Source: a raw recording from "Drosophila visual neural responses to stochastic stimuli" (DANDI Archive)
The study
The authors image neurons of the motion-detection circuit in the optic lobe of living fruit flies viewing visual stimuli. They alter ion channel expression in single cell types to ask how the timing of inputs to the direction-selective T4 (light edge) and T5 (dark edge) cells sets speed tuning.

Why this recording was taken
It is one of many across genotypes and controls, and was not chosen for what it shows. This female carries RNAi against the potassium channel slowpoke in Mi1, an excitatory input to T4. T4 and T5 express GCaMP6f, brighter when calcium rises; Mi1 is not the labelled type. Two-photon imaging, 930 nm. Left: fluorescence, fixed contrast. Right: dF/F against each pixel's 25th percentile in this clip, black -38.6% to white +474.7%. The clip covers 0 to 59.69 s, the first 780 of 12762 raw frames, four averaged per frame (about 0.31 s, assuming 13 Hz; the series header says 3 Hz). Frames are smoothed and appear already motion-corrected, so margins or jumps may be artefacts; stripes or uniform flicker are probably stray stimulus light. Scale, orientation and stimulus times are unknown.

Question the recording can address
Where and when does T4/T5 calcium signal change during this minute, if at all?

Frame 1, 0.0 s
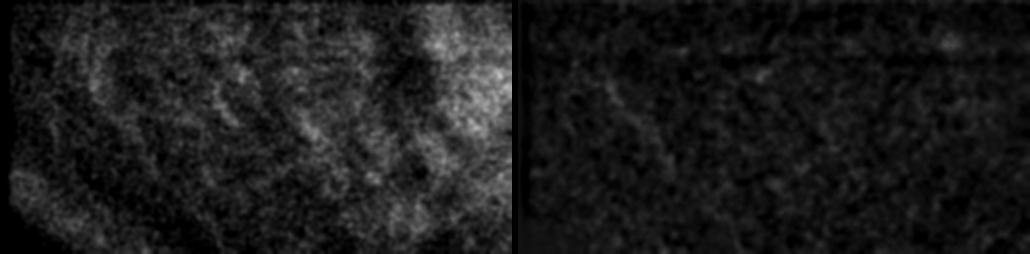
T4 and T5 are the first strongly direction-selective neurons in the fly's motion pathway. From other work, T4 dendrites in the medulla compare fast excitation from Mi1 and Tm3 with inputs of different timing from neighbouring points in visual space, and T5 makes a similar comparison for dark edges in the lobula. Both send axons to four lobula plate layers, one per preferred direction. Slowpoke is a calcium-activated potassium channel that helps repolarise neurons, so reducing it in Mi1 could reshape the excitation reaching T4, while T5 does not rely on Mi1 as a major input. GCaMP6f reports the calcium in T4 and T5 that results, not Mi1 activity itself.

At the start most T4/T5 processes are near their resting calcium level. Resting GCaMP6f outlines faint oblique strands and patches of neurite, with a brighter mass at one edge that is probably denser neuropil or stronger expression, though the layers cannot be assigned here. In dF/F, one thin oblique strand and a small spot, enlarged in the close-up, sit slightly above baseline. These may be weak local calcium signals in a few processes, but a single noisy frame cannot exclude photon noise or slight motion. No widespread response is visible.

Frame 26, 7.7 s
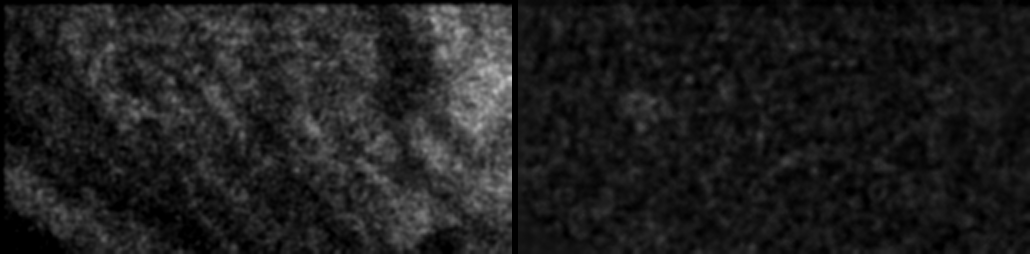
T4 and T5 stay close to their resting calcium through these eight seconds, with no coordinated rise in any group of processes. The dense neuropil keeps its brightness apart from shifting grain. At 0.3 s a bent neurite and the thin oblique strand running from it are weakly raised together, then fade by 1.2 s. The tissue sits slightly displaced in the very first frame, but the pair is still there once it has settled, so a brief calcium signal is at least as likely as movement.

From about 7.4 s the background begins to brighten slowly and evenly. A rise like that is probably stray stimulus light, so the screen the fly sees is starting to get brighter. At 7.7 s a small diffuse patch of neurite is slightly raised close to where the bent neurite was. It could be a weak local response to that change, though it appears in one frame only.

In other work T4 and T5 respond to edges moving in their preferred direction, so the calm before this probably means little effective motion drive. It cannot be attributed to slowpoke loss in Mi1.

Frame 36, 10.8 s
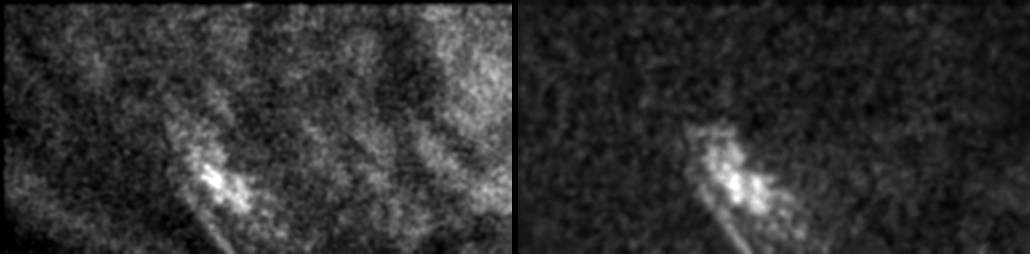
A local group of T4/T5 processes has now fired up strongly, the first clear calcium response in the clip. It begins at 10.2 s as a small cluster of neurites at one imaged border. By 10.8 s the signal is strong in a neighbouring patch deeper in the field, with a thin process beside it, while the first cluster has dropped to about half its 10.5 s peak. The patch rises severalfold in raw GCaMP6f.

The fly is probably seeing a light edge. Since about 7.4 s the background has climbed by a similar raw amount in unlabelled gaps and dense neuropil, as stray light would if a bright area were spreading over the screen. That slow, even rise cannot produce a compact moving patch, but it fits T4, the light-edge detector, better than T5. Columns in these neuropils map visual space, so the patch moves as the edge crosses adjacent receptive fields. The cell type remains an inference, and no slowpoke effect can be read from one event.

The weak patch noted at 7.7 s did persist, as a branched neurite at 8.3 s, before vanishing by 8.6 s. It came just as the brightening began, so an early response to the same stimulus is plausible.

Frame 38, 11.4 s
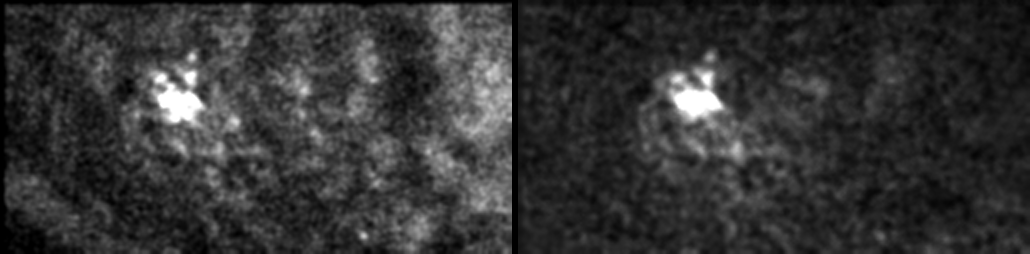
The calcium response is travelling: neighbouring T4/T5 processes are switching on in sequence while those behind them switch off. From the patch at 10.8 s, activity shifts further from the imaged border by 11.1 s, into a beaded group of neurites. By 11.4 s it sits in a compact, knobby cluster beyond, bright enough to reach the dF/F ceiling (near +475%), with only a faint trail left behind. Each group dims within about 0.3 to 0.6 s, compatible with brief calcium entry and GCaMP6f's fast decay.

This steady progression strengthens the earlier idea of an edge crossing adjacent receptive fields, since these neuropils map visual space, though a spontaneous wave is not excluded. The dense neuropil stays in place, so bulk tissue motion is unlikely. The knobs may be axon terminals or dendritic tips. Separate patches across the field also brighten weakly, but only in this last frame. Without stimulus timing, the travel speed says nothing yet about slowpoke loss.

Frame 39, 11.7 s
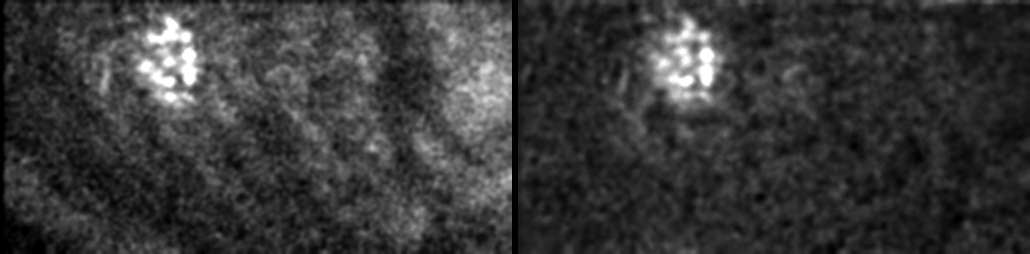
The active T4/T5 calcium signal has shifted again, onto a rounded cluster of about a dozen discrete knobs with dim gaps between them. Some of these knobs, weakly lit just beyond the bright core at 11.4 s, now reach the dF/F ceiling, while a thin process beside the cluster stays faintly raised. The knobs are probably varicosities or terminals where calcium enters locally, although a cross-sectioned neurite bundle would look similar.

The core of 11.4 s falls by about 60% in this 0.3 s, a half-decay near 0.23 s. In mammalian dendrites GCaMP6f transients fade with a half-time of roughly 0.3 s (PMC5138832), so an abrupt end to calcium entry followed by indicator decay can account for most of the drop. The tissue jitters slightly here, but far less than the distance the signal has travelled, and the dense neuropil keeps its texture. An edge driving adjacent receptive fields in turn is therefore a better explanation than one bright structure passing through the plane.

The weak patches elsewhere at 11.4 s have mostly gone and should not count as a spreading response.

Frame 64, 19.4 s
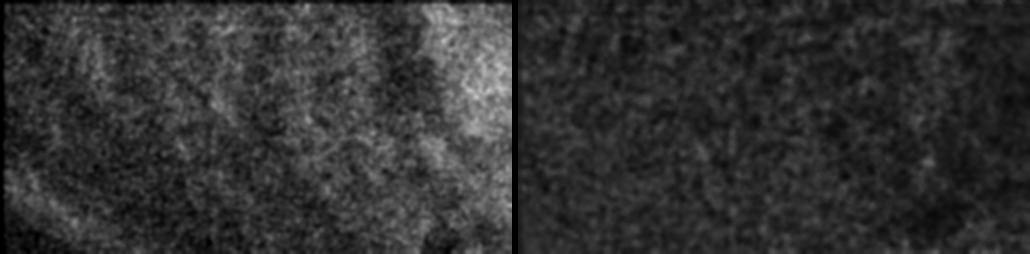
T4 and T5 finish their first sweep and then fall silent. At 12.0 s the knobby cluster reaches the opposite border of the field, and at 12.3 s curved, branching neurites beside it and a few strands further out light up with it. By 12.9 s nearly all of this is gone. The response has thus crossed the whole imaged field in about two seconds. Branching processes joining the knobs at the end are what neurites should look like, and a slow fade over several frames suits GCaMP6f decay.

The background stops climbing at about 13 s and stays raised for the following seconds, so the bright area has probably finished spreading and the screen is steadily lit. That light lifts dF/F slightly across the whole field, and the faint rises beside the dense neuropil at 15.4 and 18.2 s do not stand out from it.

The silence under steady light is informative: these cells answered while the light was spreading and not to the brightness that followed, as expected of motion detectors. It does not test slowpoke loss.

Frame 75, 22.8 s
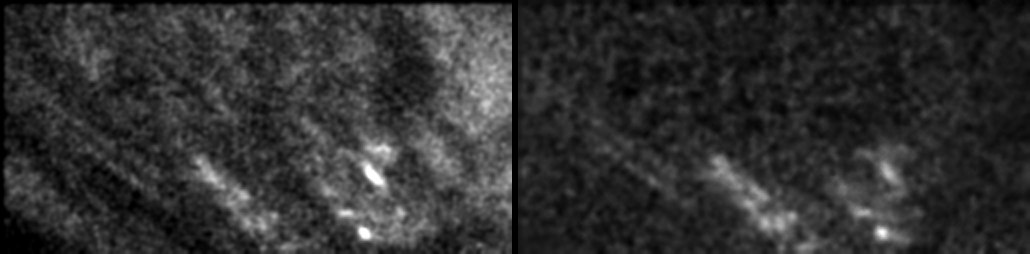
Several groups of T4/T5 processes now brighten together, after three seconds close to resting calcium. A thin oblique strand rises slightly by 22.2 s. At 22.5 s a parallel pair of strands is clear, and two clusters appear at the same border where the first sweep entered. By 22.8 s one has become a beaded bundle and the other a group of compact spots, both bright in raw GCaMP6f and dF/F.

The background has been falling since about 20 s, the reverse of what accompanied the first sweep, so a dark edge is probably now crossing the screen. T5 is then the likelier source, as the dark-edge detector. The beaded bundle lies in much the same band as the first sweep. In other work T4 and T5 cells with the same preferred direction end in the same lobula plate layer (PMC5582866), which would explain one band answering both edges if these are terminals. The strands could be the axons that supply them.

The tissue moves only slightly, and these sites were dim a frame or two earlier, so calcium entry explains the pattern better than fibres coming into focus. Cell type remains inferred, and no slowpoke effect can be read.

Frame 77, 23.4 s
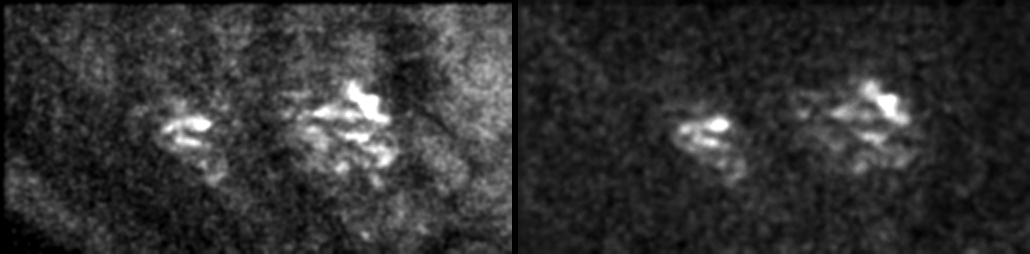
T4/T5 calcium is sweeping through two separate groups of processes at once, with both fronts moving away from the imaged border, in the same direction as the first sweep. In the beaded bundle, the end nearest the border dims as its middle peaks at 23.1 s, and by 23.4 s a short knobby cluster at the far end is brightest. The second group advances in step: its spots near the border fade while a branched cluster beyond them reaches the dF/F ceiling.

The dense neuropil and resting strands stay roughly in place while both fronts travel, which argues against a focal shift.

The background is still falling, so a dark edge moving across the screen probably drives both groups, each mapping the same visual space. The bundle reuses the band of the first sweep. The second group barely joined that sweep, so it may belong to cells answering mainly the dark edge, perhaps in another lobula plate layer or in dendrites. That is a guess. The fading behind each front is within what GCaMP6f allows. The sweep alone reveals no slowpoke effect.

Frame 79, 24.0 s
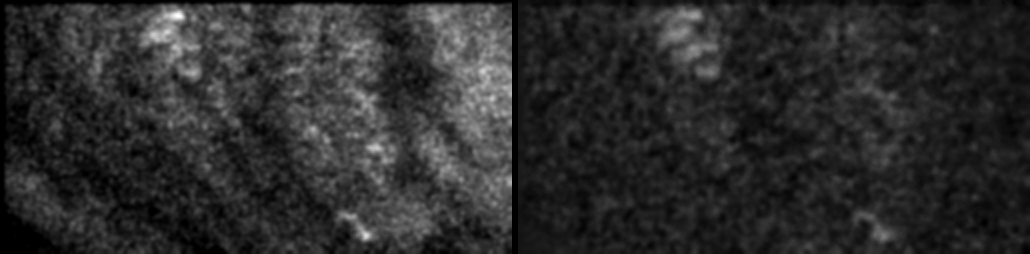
The T4/T5 response is ending in one group of processes while a weaker front continues in the other. Where the branched cluster peaked, calcium signal drops by 23.7 s and is barely above rest by 24.0 s, leaving an afterglow in much the same place. Beyond the knobby cluster, a diffuse set of processes lights at 23.7 s while the old site still glows faintly, and by 24.0 s patches near the far edge of the field remain raised, the last part of the path the first sweep took.

This fading in place, with the dense neuropil still present, favours calcium: entry probably stops and GCaMP6f decays over a few hundred milliseconds. The continuing front fits an edge reaching further receptive fields, though its weaker signal could mean fewer active processes in this plane. A thin strand that sharpens at 23.7 s and then vanishes suggests some movement persists.

A small hooked neurite at the border is also raised. It lies where the second group first lit at 22.5 s, and its signal fell at 23.4 s before rising again, so calcium may be entering that process a second time or for longer than in its neighbours.

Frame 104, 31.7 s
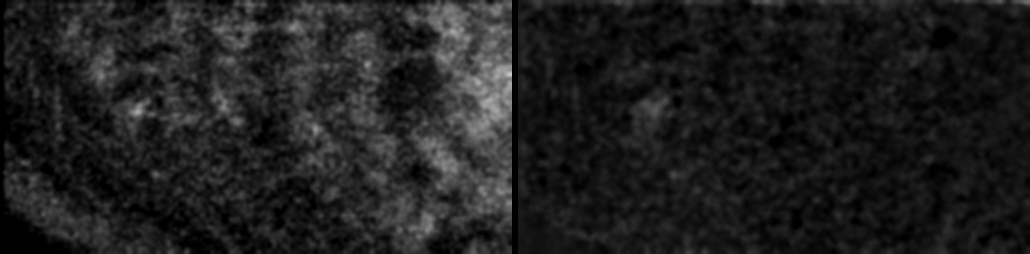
T4 and T5 have returned to resting calcium after the sweep. The patches at the far edge of the field are off by 24.6 s. The small hooked neurite stays raised to 24.9 s, then switches off by 25.2 s. A faint diffuse rise remains about where the branched cluster had been, and it is gone by 26.5 s. Lingering a second or more in one place suits GCaMP6f decay with some late calcium entry.

The background reaches its low level at about 25 to 26 s and stays there, so the dark edge has probably finished crossing and the screen is steadily dark. T4 and T5 are as quiet here as they were under steady light, which again points to motion rather than brightness as the drive.

At 31.7 s a small patch of neurite among the faint strands is weakly raised in both raw signal and dF/F. It is at the site of the patch seen at 7.7 s, almost exactly 24 s later, and the background is again about to rise. A repeated response at the start of a light edge is now likelier than slight movement. The quiet does not test slowpoke loss.

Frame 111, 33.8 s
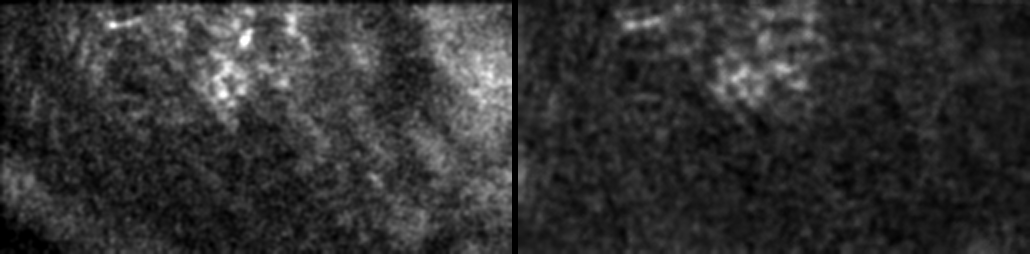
A third T4/T5 response has begun, and it travels the other way. Calcium enters at the opposite border, where the first sweep left the field. Between 32.9 and 33.2 s knobs switch on there, by 33.5 s they form a bright cluster, and by 33.8 s that border has mostly dimmed while knobs further in, toward the border where the first two sweeps began, are active. The dense neuropil stays in place.

The background has been rising again since about 32 s, so another light edge is probably crossing the screen, now in the reverse direction, with T4 the likelier source. T4 and T5 fire for one direction and are suppressed for the opposite one (PMC5582866), so this sweep should involve a different set of cells from the first.

The weak patch at 31.7 s resolves into a branched neurite at 32.0 s, then fades by 32.6 s. The same neurite fired at 8.3 s, also as the light began to grow.

Strands beyond the tip of the field brighten at 33.2 s. Similar strands lit at 12.3 to 12.6 s, when the first sweep reached this same border, so activity at one place in the visual map explains them better than a focal shift. No slowpoke effect can be inferred.

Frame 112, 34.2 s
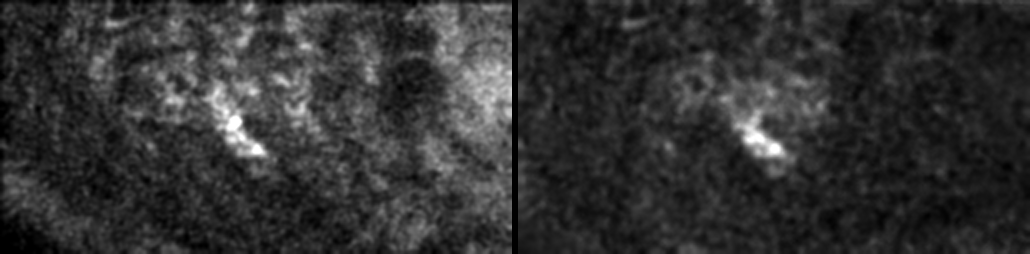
The third T4/T5 response is advancing toward the border where the first two entered, opposite to their course. Calcium now peaks in a compact, forked group of neurites, reaching the dF/F ceiling where there was almost no signal 0.3 s earlier. The knobs active at 33.8 s have dropped to a diffuse glow at much the same site, as expected if calcium entry has stopped and GCaMP6f is still decaying.

The forked group does not lie in the band that carried the first two sweeps. It sits in a neighbouring parallel band with only slight overlap, and the old band stays near its background level. Adjacent bands answering opposite directions are what the lobula plate would show, where each layer receives T4 and T5 cells of one preferred direction (PMC5582866). These knobs are therefore probably axon terminals in two neighbouring layers, though no anatomical marker confirms it.

A dimmer group alongside the front rises too, perhaps neighbouring columns with weaker drive or partly out of plane. A dark gap beside the dense neuropil hints at slight movement, too small to shift the response between bands. The sweep still says nothing about slowpoke loss in Mi1.

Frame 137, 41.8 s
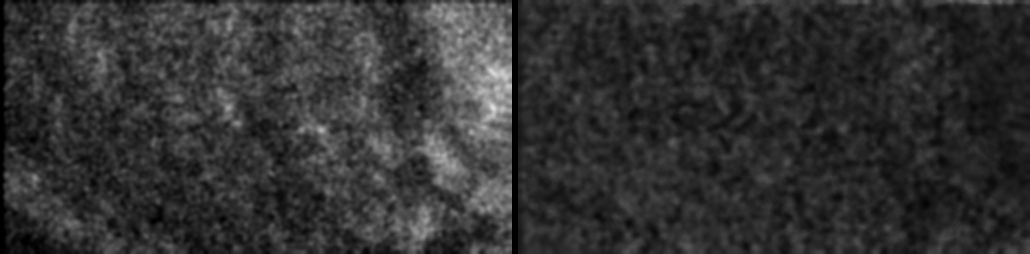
T4 and T5 have finished the third response and returned to resting calcium. The forked group falls from the dF/F ceiling to baseline within 1.2 s. From 34.8 to 35.4 s a weakening streak and then a diffuse patch carry the front to the border where the first two sweeps entered, so this one has crossed the field in the reverse direction. A short resting neurite stays visible where the upper part of the forked group had been, as expected of neurites that stay in the plane.

At 36.6 s several thin oblique strands on the other side of the field brighten in both raw GCaMP6f and dF/F. They remain faintly visible at 38.2 s with dF/F back at baseline, which favours brief calcium entry, perhaps in cells driven late in the stimulus. A small focal shift remains possible, and the bright line along the margin is less trustworthy.

The background levels off at about 37 s and stays high to 41.8 s, so the light edge has probably finished and the screen is steadily lit. As after the first sweep, the cells are quiet under that light. If the pattern holds, the next change should be a darkening near 44 s. The quiet itself says nothing about slowpoke loss.

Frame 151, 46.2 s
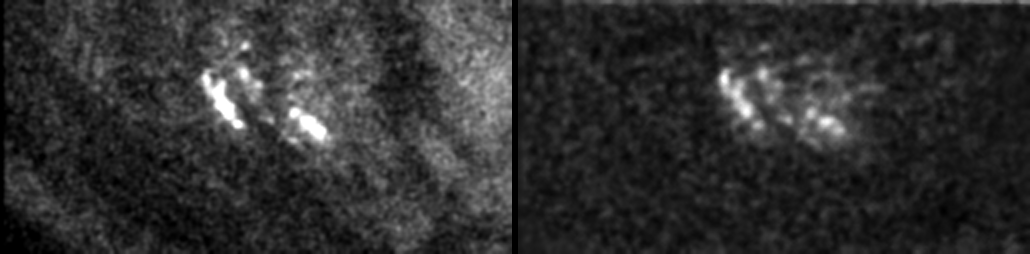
A fourth T4/T5 response has begun, and like the third it enters from the border where the first sweep left. Calcium rises in knobbed neurites there by 45.5 s, after quiet until at least 44.6 s. By 46.2 s those neurites have largely dimmed, while a beaded oblique bundle and a separate compact cluster further along are bright.

The background has been falling since about 43.7 s, so a dark edge is probably crossing in the reversed direction, and T5 is the likelier source. The beaded bundle lies in the band of the third sweep, and the band of the first two stays silent. One band thus answers light and dark edges of the same direction and not the opposite one, as expected of a lobula plate layer shared by T4 and T5. The compact cluster occupies a further band between this one and the second group of the second sweep. Both dark edges have therefore recruited an extra group.

Faint resting neurites lie close to where both groups light up, which favours calcium entering neurites already in the plane. At 42.8 s strands and two knobs flash while the whole tissue jumps, and the stripes at 42.5 and 43.4 s belong to the same episode, so those probably reflect movement. Slowpoke's role remains untested.

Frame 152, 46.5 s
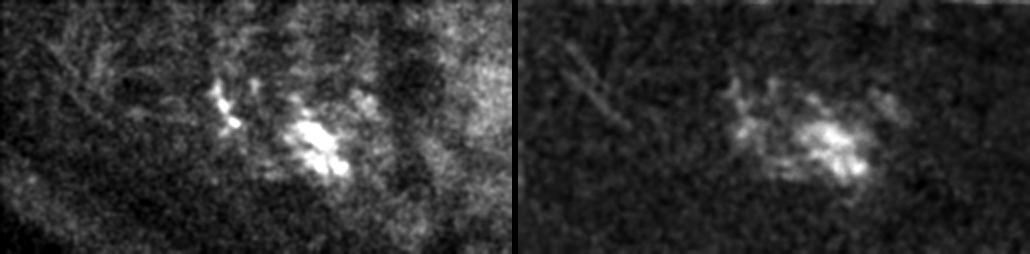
The fourth T4/T5 response is now strongest in the deeper compact cluster, which recruits more processes as the beaded bundle switches off. In 0.3 s the cluster grows from a few knobs into a broad, lobed group extending toward the border where the first two sweeps entered, with dF/F near its ceiling. Its earlier knobs' site stays bright, so this is recruitment with overlap, as expected if an edge enters adjacent receptive fields before GCaMP6f has decayed behind it.

The bundle dims most at the end nearest the border where this sweep entered, keeping signal at its leading end, with only weak patches beyond. Both fronts therefore move the way the third sweep did, opposite to the first two.

A pair of thin parallel strands across the field also brightens. A similar pair lit at 22.5 s, 24 s earlier and also while the screen was darkening, so it may be axons of cells driven by dark edges, which would make them T5. That is a guess, and slight movement here could contribute. The localised cluster growth is harder to explain that way. Slowpoke's role remains untested.

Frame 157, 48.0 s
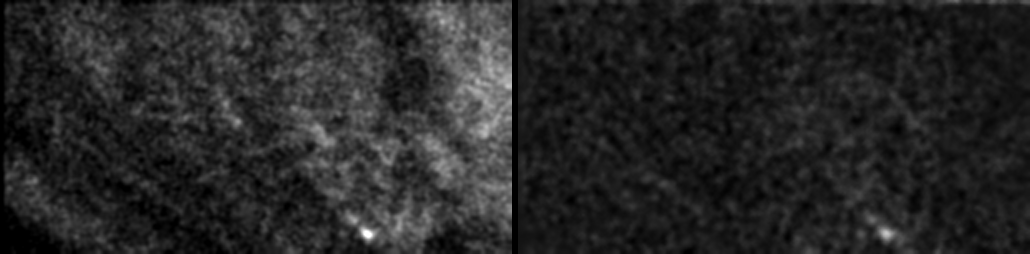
The fourth T4/T5 response has run its course and is ending, with one small site at the far edge of the field still active. The lobed cluster turns into a weaker, elongated spread of neurites by 46.8 s, and by 47.1 s the strongest calcium signal is in a few knobs further on. The sweep therefore ends at the border where the first two began, having followed the same direction as the third. Short resting neurites remain visible where both groups fired, so calcium entry has probably stopped in processes that stay in the plane.

One far knob fades after 47.1 s but is still raised at 48.0 s, while most of the cluster fell much faster. It lies where the small hooked neurite stayed active after the second sweep, also during a darkening. GCaMP6f decay alone does not explain such a tail twice in one place, so continued calcium entry there is likely, though focus could contribute.

Across the field, the strand pair seen at 46.5 s fades, and a different parallel strand is raised from 47.1 to 47.7 s. Its persistence hints at later-driven neurites, but small movement remains possible. Slowpoke's role stays untested.

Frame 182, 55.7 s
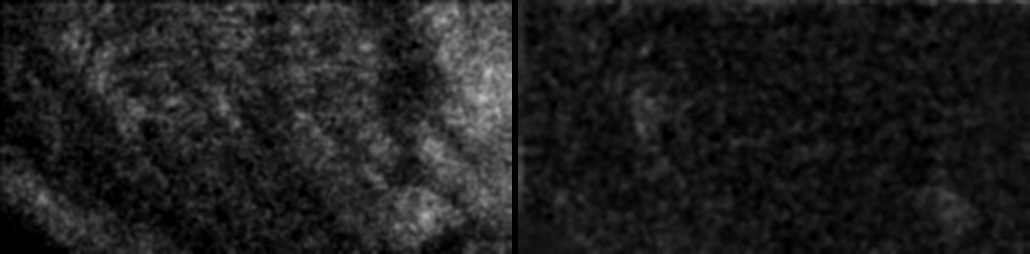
The fourth T4/T5 response ends later than I suggested: the far knob stays nearly as bright at 49.2 s as at 48.0 s, and is gone by 50.5 s. A plateau this long exceeds GCaMP6f decay, so calcium probably kept entering that process, perhaps because its drive persisted, unless a brief focal shift held it in view.

No sweep follows. Instead, a rounded patch of neuropil near the dense mass rises faintly by 51.7 s, is clearer at 53.2 and 54.5 s, and weakens by 55.7 s without travelling. Sustained weak calcium could produce this, but its outline changes and resting texture shifts, so slow focal drift is at least as likely.

At 55.7 s a neurite patch among the faint strands across the field is weakly raised. Similar patches at 7.7 and 31.7 s preceded the first and third sweeps by one to three seconds, suggesting a roughly 24 s cycle containing two sweeps. A sweep starting around 57 to 58 s would support that; slowpoke's role stays untested.

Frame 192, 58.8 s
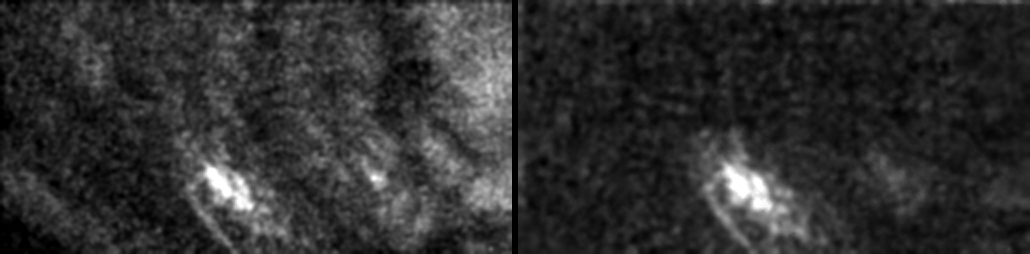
A fifth T4/T5 response is under way, and the branched neurite has again fired before it. The weak patch at 55.7 s resolves by 56.0 s into a bright node with thin branches. It fades in place through 57.2 s and is gone by 57.8 s, which fits calcium entry followed by GCaMP6f decay better than movement. The background starts to rise at about 56 s, as it did at 7.4 and 32 s, so this neurite has now answered the start of each brightening, 24 s apart. It may belong to a cell whose receptive field a light edge reaches early.

Calcium then rises at the imaged border at 58.2 s, and by 58.8 s fills a compact, lobed cluster deeper in, beside a thin process, much as at 10.8 s. The response has returned to the border where the first two sweeps entered and to their band, so the direction of motion has switched back from that of the third and fourth. With the background rising, a light edge is the likeliest drive and T4 the likelier cell. Onset is about 48 s after the first sweep. A second group further across is only weakly raised.

The rounded patch beside the dense neuropil has faded, leaving its cause unresolved. Slowpoke's role remains untested.

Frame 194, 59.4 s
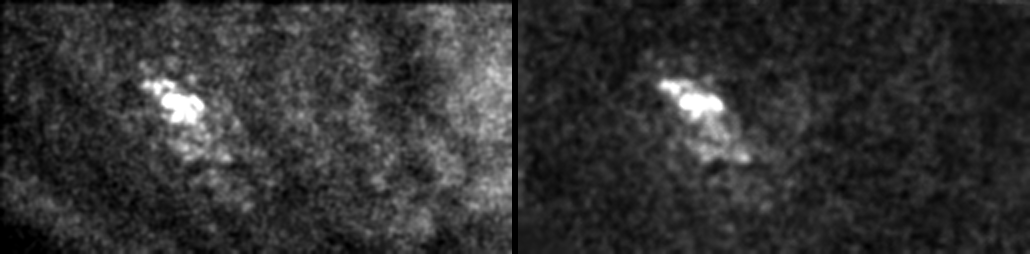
The fifth T4/T5 response is sweeping along the path of the first, recruiting new neurites while those behind fade. By 59.1 s, calcium spreads from the earlier lobed cluster into a longer, dimmer group with one bright knob. At 59.4 s a compact knobby cluster further in reaches the dF/F ceiling, trailing a fainter glow. This closely repeats the sequence from 10.8 to 11.4 s, 48 s later, in the same band and the same direction, as expected if the same light edge has returned. The glow suits GCaMP6f decay.

The second group fades by 59.1 s without a front. The second and fourth sweeps did recruit extra groups, and both came while the screen darkened, so those groups probably favour dark edges. The third sweep, though also on a brightening screen, ran the other way in the neighbouring band.

The sweeps are unevenly spaced although the background brightens every 24 s. An edge entering from the other side of the screen would reach these receptive fields at a different delay, which could explain the difference. The sweep is unfinished, and without a control comparison slowpoke's role stays untested.

